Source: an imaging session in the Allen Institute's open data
# Cells that fill the pauses, and responses that appear only on the run

For about three minutes at the start of this experiment, a piece of visual cortex appeared to work backwards. The mouse sat still while high-contrast stripes drifted across the screen, and the neurons, taken together, were more active late in the gray pauses than during the steady drift of the stripes. A tuned minority was reporting the stimuli on time. But another small group, which supplies half of the circuit's detectable activity when there is nothing to see, was being switched off by the stripes and released in the pauses.

The same tissue held a second surprise. Some cells answered a particular moment in a film almost every time the mouse was running and almost never when it was still, although the total activity was much the same. In this circuit, the size of a stimulus and the movement of the animal did much to decide which cells took part.

## The circuit and the experiment

The cells are excitatory neurons in layer 2/3 of primary visual cortex. They combine visual input from layer 4 with input from their neighbors, from local inhibitory cells and from other cortical areas, and they pass the result to higher visual areas. They are known to fire sparsely.

A six-month-old female mouse, whose excitatory cells made the calcium indicator GCaMP6s, was imaged for an hour at six depths between 146 and 226 micrometers, six times a second. Of 1,516 cell outlines, 1,168 remained after likely repeat views of the same cell were merged. Activity is given mostly as the rate of calcium transients, meaning sharp rises in a cell's fluorescence that stand clear of noise and of the glow of surrounding fibers. These probably reflect bursts and miss many single spikes. The median cell produced 0.6 per minute.

The mouse had no task. It saw gratings (stripes drifting in 12 directions, two seconds on and one second off) that, in separate blocks, either filled the screen or were confined to a patch. It also saw flashed spots, photographs, 30 showings of a 30-second film, and five minutes of blank gray. It moved on its wheel for 37% of the time, typically at about 50 cm/s. All measurements below come from this one session. The mechanisms are interpretations, since no inhibitory cells were recorded.

## Four percent of the cells supply half the transients on a blank screen

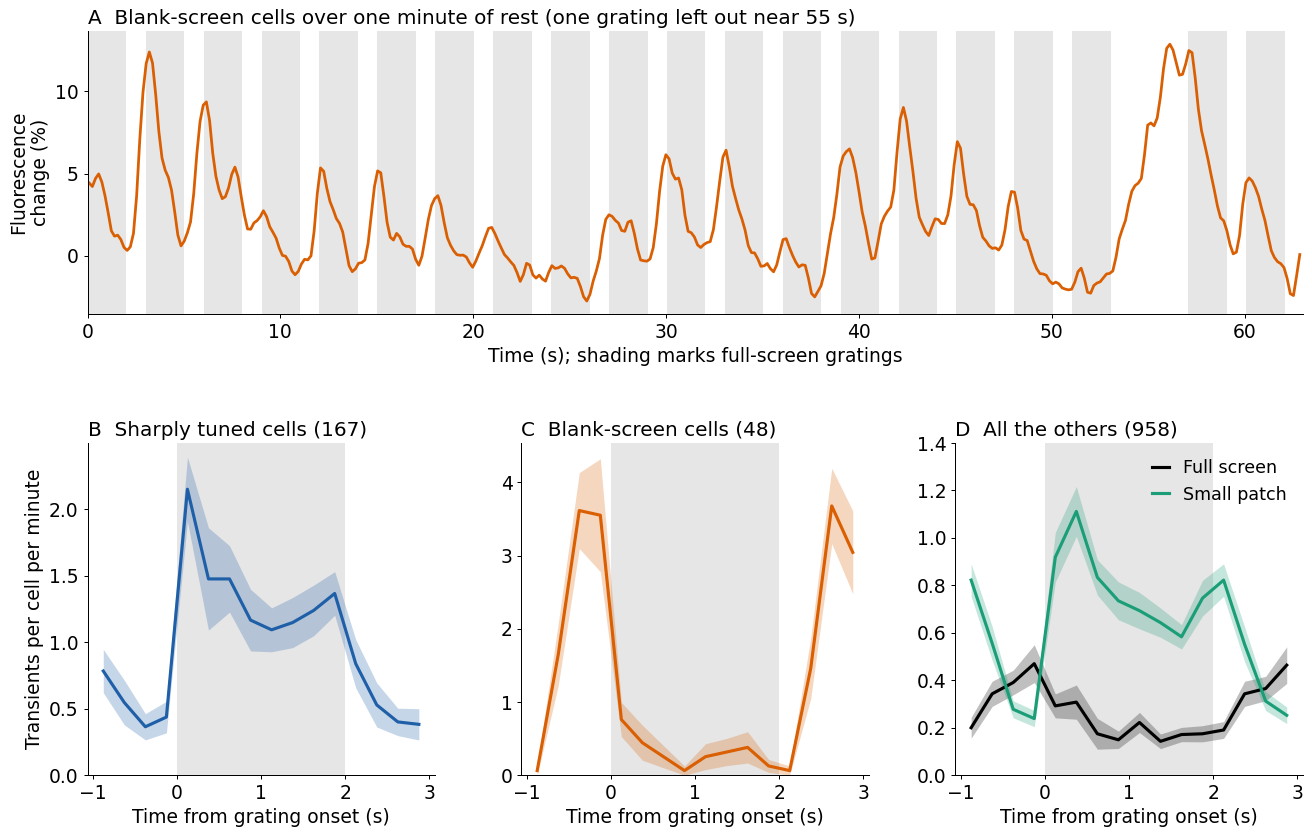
During five minutes of blank screen, 64% of the cells produced no detectable transient. Against this quiet background, 48 cells stood out by being repeatedly active, and more than twice as active as they were during natural scenes. I will call them blank-screen cells. The trait lasted. In separate gray intervals later in the hour, under a minute in all, they produced 4.7 transients per minute against 0.21 for the other cells. That was 49% of all the transients, from 4% of the population.

Full-screen gratings, which played no part in picking these cells, nearly silenced them. Their fluorescence built up in the pauses and decayed during the stripes (panel A). Over the 60 gratings of the opening rest, their rate was 0.19 per minute during the sustained part of the stimulus and 3.6 in the second half of the pause, a nearly twentyfold difference (panel C; bands show standard errors). Most of the fall came within a quarter of a second of the grating's appearance. Recovery was slower: the cells stayed silent for about a quarter of a second after it vanished and regained their rate after half to three quarters of a second.

This looks like release from suppression more than a response to the stimulus ending. On the three occasions in this period when a grating was left out, the cells carried on at 5 to 9 transients per minute, and they had also been active before the first stimulus of the day. The suppression was still there some 45 minutes later (0.47 during gratings and 2.2 in the pauses). A grating patch, which leaves most of the screen gray, only halved their rate.

These cells were scattered among the others and were found at all six depths. Their signals were unusually clear, but that does not explain their behavior, because other cells with equally clear signals produced only about a tenth as many transients on gray. Nor were they blind. During later photographs and film they were about as active as the average cell, and 27% distinguished one grating from another.

Other work has shown that layer 2/3 contains many pyramidal cells that prefer low contrast, and that inhibitory cells expressing the peptide VIP are suppressed by strong gratings (Millman and colleagues, 2020). VIP cells inhibit somatostatin cells, which in turn inhibit pyramidal cells. My guess is that blank-screen cells sit close to threshold and fire whenever somatostatin inhibition lapses. Whatever the cause, much of this tissue's detectable "spontaneous activity" belonged to a small, identifiable set of neurons.

## For three minutes, the wider population also favored the pauses

During the opening rest, 167 sharply tuned cells, identified from other trials and including five blank-screen cells, behaved as expected (panel B). They produced 1.2 transients per minute during gratings and 0.35 in the pauses. Their punctual responses rule out a clock error as the cause of the reversal.

The 958 cells belonging to neither group went the other way, with 0.17 during gratings and 0.42 in the pauses (panel D, black; the patch, in green, excited them instead). These are pooled rates, and two thirds of the cells produced no transient at all in this period. Their resting rate on a long blank screen was 0.22, so their rise may include a true rebound.

Over all cells, activity was 0.32 during the sustained part of the gratings and 0.56 late in the pauses. More than half of this gap disappears if the burst at grating onset and the quiet start of the pause are counted. The reversal appeared at most depths and on trials with no detected eye movement. It did not obscure the stimulus: direction could be read from the population on 95% of these trials.

Unlike the behavior of the blank-screen cells, the reversal of the 958 did not last. In a second rest with the same gratings, late in the hour, those cells were equally active during gratings and pauses (0.37 and 0.35). During running they slightly favored the gratings. Pupil size was nearly the same in the two rests, but the visible area of the eye was only about half as large in the second. Narrowed lids might have weakened the suppression. Against a simple loss of input, the tuned cells were more active in the second rest. Familiarity or a change in brain state could equally be responsible, and this session cannot separate them.

## Activity peaks during slow steps, but fidelity peaks at speed

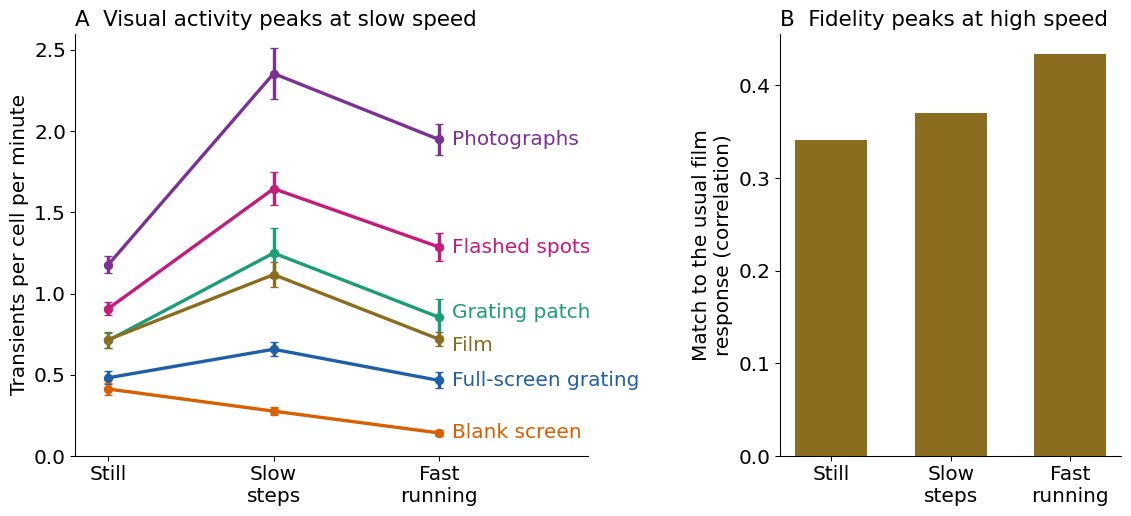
Running is widely reported to strengthen responses in visual cortex. Here the relation rose and then fell (panel A, where grating rates include the pauses). During visual stimulation, the cells were on average 69% more active during slow stepping (3 to 20 cm/s) than at rest, but only 15% more active during fast running (above 40 cm/s). Slow stepping gave the highest rate, or tied for it, in all ten stimulus blocks. Photographs drew 1.2, 2.4 and 2.0 transients per minute at rest, slow and fast. The film drew 0.72, 1.12 and 0.72. Among 690 sufficiently active cells, 59% were most active during slow steps.

Slow stepping often accompanies starts, stops and eye movements, but the peak survived the removal of saccades and blinks. It remained more than ten seconds into a bout of movement, and when the three states were compared at similar pupil sizes. Brain motion probably added little. Downward jumps in fluorescence, which motion should produce about as readily as upward ones, were only about 1% as common as transients during slow steps.

On the blank screen, movement had the opposite effect. Activity fell from 0.41 at rest to 0.28 during slow steps and 0.14 during fast running. Most of that running came early in the blank period, so time could contribute, but the pauses between gratings showed a drop too (0.41 at rest and 0.28 when moving).

More activity did not mean a more faithful signal. The match between the population's pattern at a given moment of the film and its usual pattern at that moment was 0.34 at rest, 0.37 during slow steps and 0.43 during fast running (correlations; panel B). The repeatable part of the response was about equally large at the two speeds. So the extra activity during slow steps was mostly not locked to the film, and fast running kept the signal while shedding the excess. The eye probably plays a part. Gaze wandered most during slow steps and least during fast running, and matching it removed about a quarter of running's advantage over rest.

Cells with a preferred intermediate speed are known from other recordings, as is better coding without more activity in higher visual areas (Christensen and Pillow, 2022). Voltage imaging shows that arousal first depolarizes and then hyperpolarizes primary visual cortex (Shimaoka and colleagues, 2018). A plausible account is that movement brings both excitation and inhibition, with inhibition catching up during sustained fast running. Slow stepping may also include fidgeting or grooming, which the wheel cannot distinguish from walking.

## Running opens a gate for one in five reliable film cells

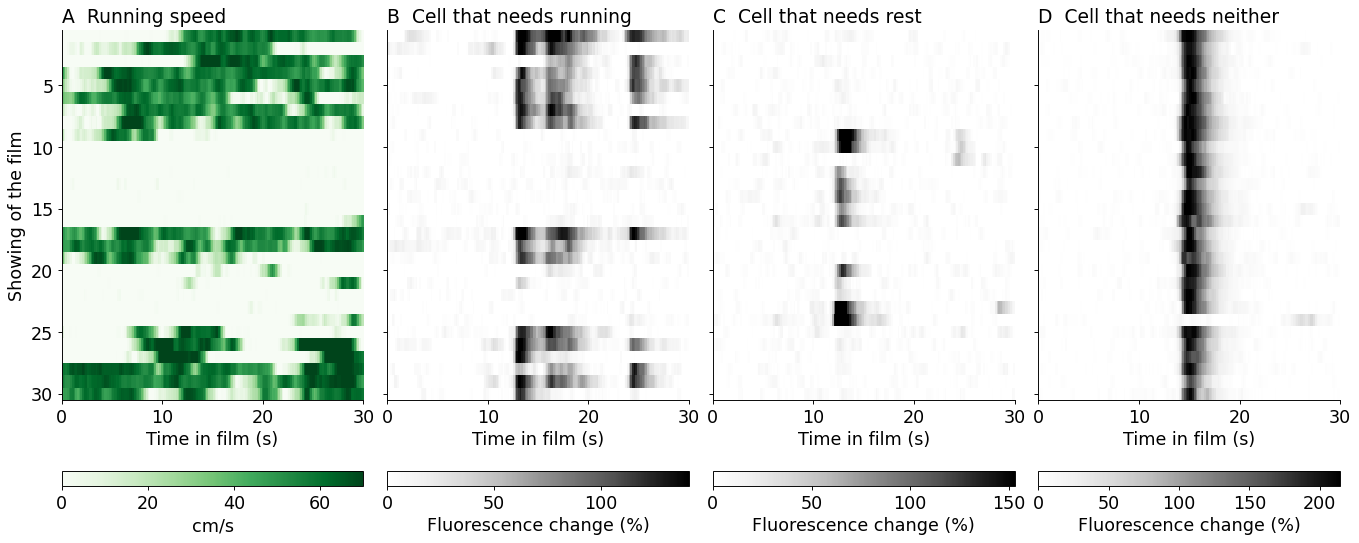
The film evoked the same total activity at rest and in fast running, but partly from different cells. Of 245 cells with highly repeatable film responses, 46 (19%) lost more than three quarters of their main response when the mouse was still. Eight did the reverse. When responses were paired with the running record of the wrong showings, no more than a few cells met the first standard. About half of the 245 changed by less than a factor of two.

The extreme cases were nearly all-or-none. The cell in panel B responded 13 seconds into the film on 17 of 18 showings with running and on none of 12 without. The cell in panel C responded at almost the same moment on 11 of 12 still showings and 1 of 18 running ones. The cell in panel D responded on 29 of all 30, so the film was reaching the cortex in both states.

Most running-dependent cells were not simply reporting movement. They fired at particular moments in the film, nearly a third of them in the same two seconds, and 37 of the 46 produced no transient during more than a minute of fast running in front of the blank screen. These responses needed the scene and the running together. Cells picked for this property in one half of the showings kept it in the other half, where their resting response was 9 to 13% of their running response.

The cells were not blind at rest, however. About four in ten distinguished among gratings or photographs while the mouse was still. With the other stimuli they were about as active at rest as the average cell, and movement roughly tripled their rate.

The eye is the obvious rival explanation for the gate, since gaze shifted and the lids opened with running. Yet the resting film response stayed near a tenth of the running response with gaze matched, with the eye well open, and in the few still moments with a large pupil. The gate therefore seems to follow movement more closely than pupil-linked arousal.

A threshold could produce this. If a cell's visual input falls just short of causing a burst, a modest lift during running would turn nothing into a full response, and the indicator's bias toward bursts would sharpen the contrast. The rest-dependent cells require something more, such as inhibition recruited by running. Part of the change could also be inherited, because arousal alters even the output of the retina (Schröder and colleagues, 2020).

Two blank-screen cells showed an equally sharp division with no picture at all. On gray, one produced 51 transients during 161 seconds of rest and none during 68 seconds of fast running. The other produced none at rest and 21 while running fast. They are selected extremes, but they show that cells sharing a liking for an empty screen can depend on opposite states.

## A small grating usually drives more activity than a large one

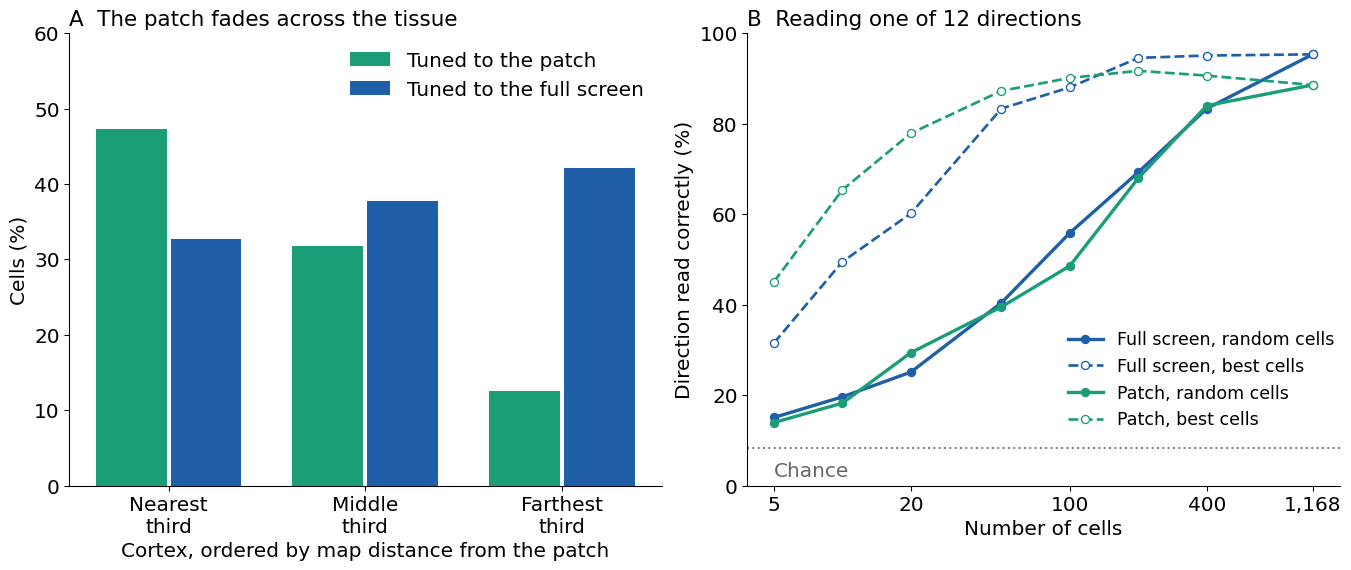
During movement, cells produced 1.19 transients per minute with the grating patch and only 0.64 with the full screen. At rest the rates were 0.86 and 0.50, but that gap came from the start of the hour, when it was more than twofold. Late in the hour, when the resting mouse watched the full screen through narrowed lids, the two sizes drew similar rates.

The two sizes also engaged substantially different cells. In all, 357 cells (31%) were tuned to the direction or stripe width of the patch and 438 (38%) to those of the full screen. The 169 tuned to both exceeded the 134 expected if the two properties were unrelated, but made up less than half of either group.

Some of this is geometry. The cells' receptive fields, the parts of the screen they respond to, shifted steadily across the tissue, and the patch appears to have been off center for most of them. Tuning to the patch fell from 47% of cells in the third of the tissue mapped nearest to it to 13% in the farthest third (panel A). Many cells that responded only to the full screen probably just lay outside the patch.

Geometry cannot explain the opposite loss, because the full screen covers the patch. In the nearest third, the median patch-tuned cell kept only 22% of its response when its favorite grating was enlarged. This is surround suppression, which other work attributes in part to somatostatin cells that pool excitation over a wide area of cortex (Adesnik and colleagues, 2012). The same inhibition could silence the blank-screen cells, which were likewise suppressed far more by the large grating than by the small one.

## Fifty well-chosen cells do the work of four hundred

Together, the cells identified which of 12 directions had been shown on 95% of held-out full-screen trials and 89% of patch trials, where chance is 8% (panel B). For the full screen, 100 random cells gave 56% and 400 gave 83%. The 50 best, chosen on separate trials, also gave 83%. Information was thus unevenly spread, as expected if only the best-matched cells cross threshold. It was also redundant, since leaving out the best 50 cost only about four percentage points.

This code tolerated the changes described above. Full-screen accuracy was 94% at rest and 96% during movement. A readout learned at the start of the hour was 89% correct near the end. One learned at one grating size was 61 to 68% correct at the other, probably because cells tuned to both sizes mostly kept their preference: 70% stayed within 30 degrees.

Movement itself was less sharply represented. Whether the mouse was moving in a given second could be read with 71% accuracy from 100 random cells, 81% from the best 20 and 85% from all, against a chance level of 50%, and brain motion may have helped. That fits a circuit in which running mostly sets the conditions for visual responses and seldom drives cells by itself.

## The previous stimulus leaves only a small mark

Although full-screen gratings suppressed some cells into the following pause, a grating had no detectable specific effect on the next response. Tuned cells' responses after a grating of similar direction were within about 10% of those after a roughly perpendicular one, a difference within chance. No strong direction-specific adaptation outlasted the second of gray, though a loss of up to a fifth could have been missed.

Photographs followed one another about three times a second with essentially no pause, and here order mattered somewhat. The 118 pictures were shown in two fixed sequences. A selective cell's response to its best picture, identified in one sequence, was 12 to 18% smaller in the other sequence than in fresh repeats of the first. Short-lived adaptation could do this, but so could calcium lingering from neighboring pictures. Either way, the effect was small beside those of stimulus size and movement, each of which could remove most of a cell's response.

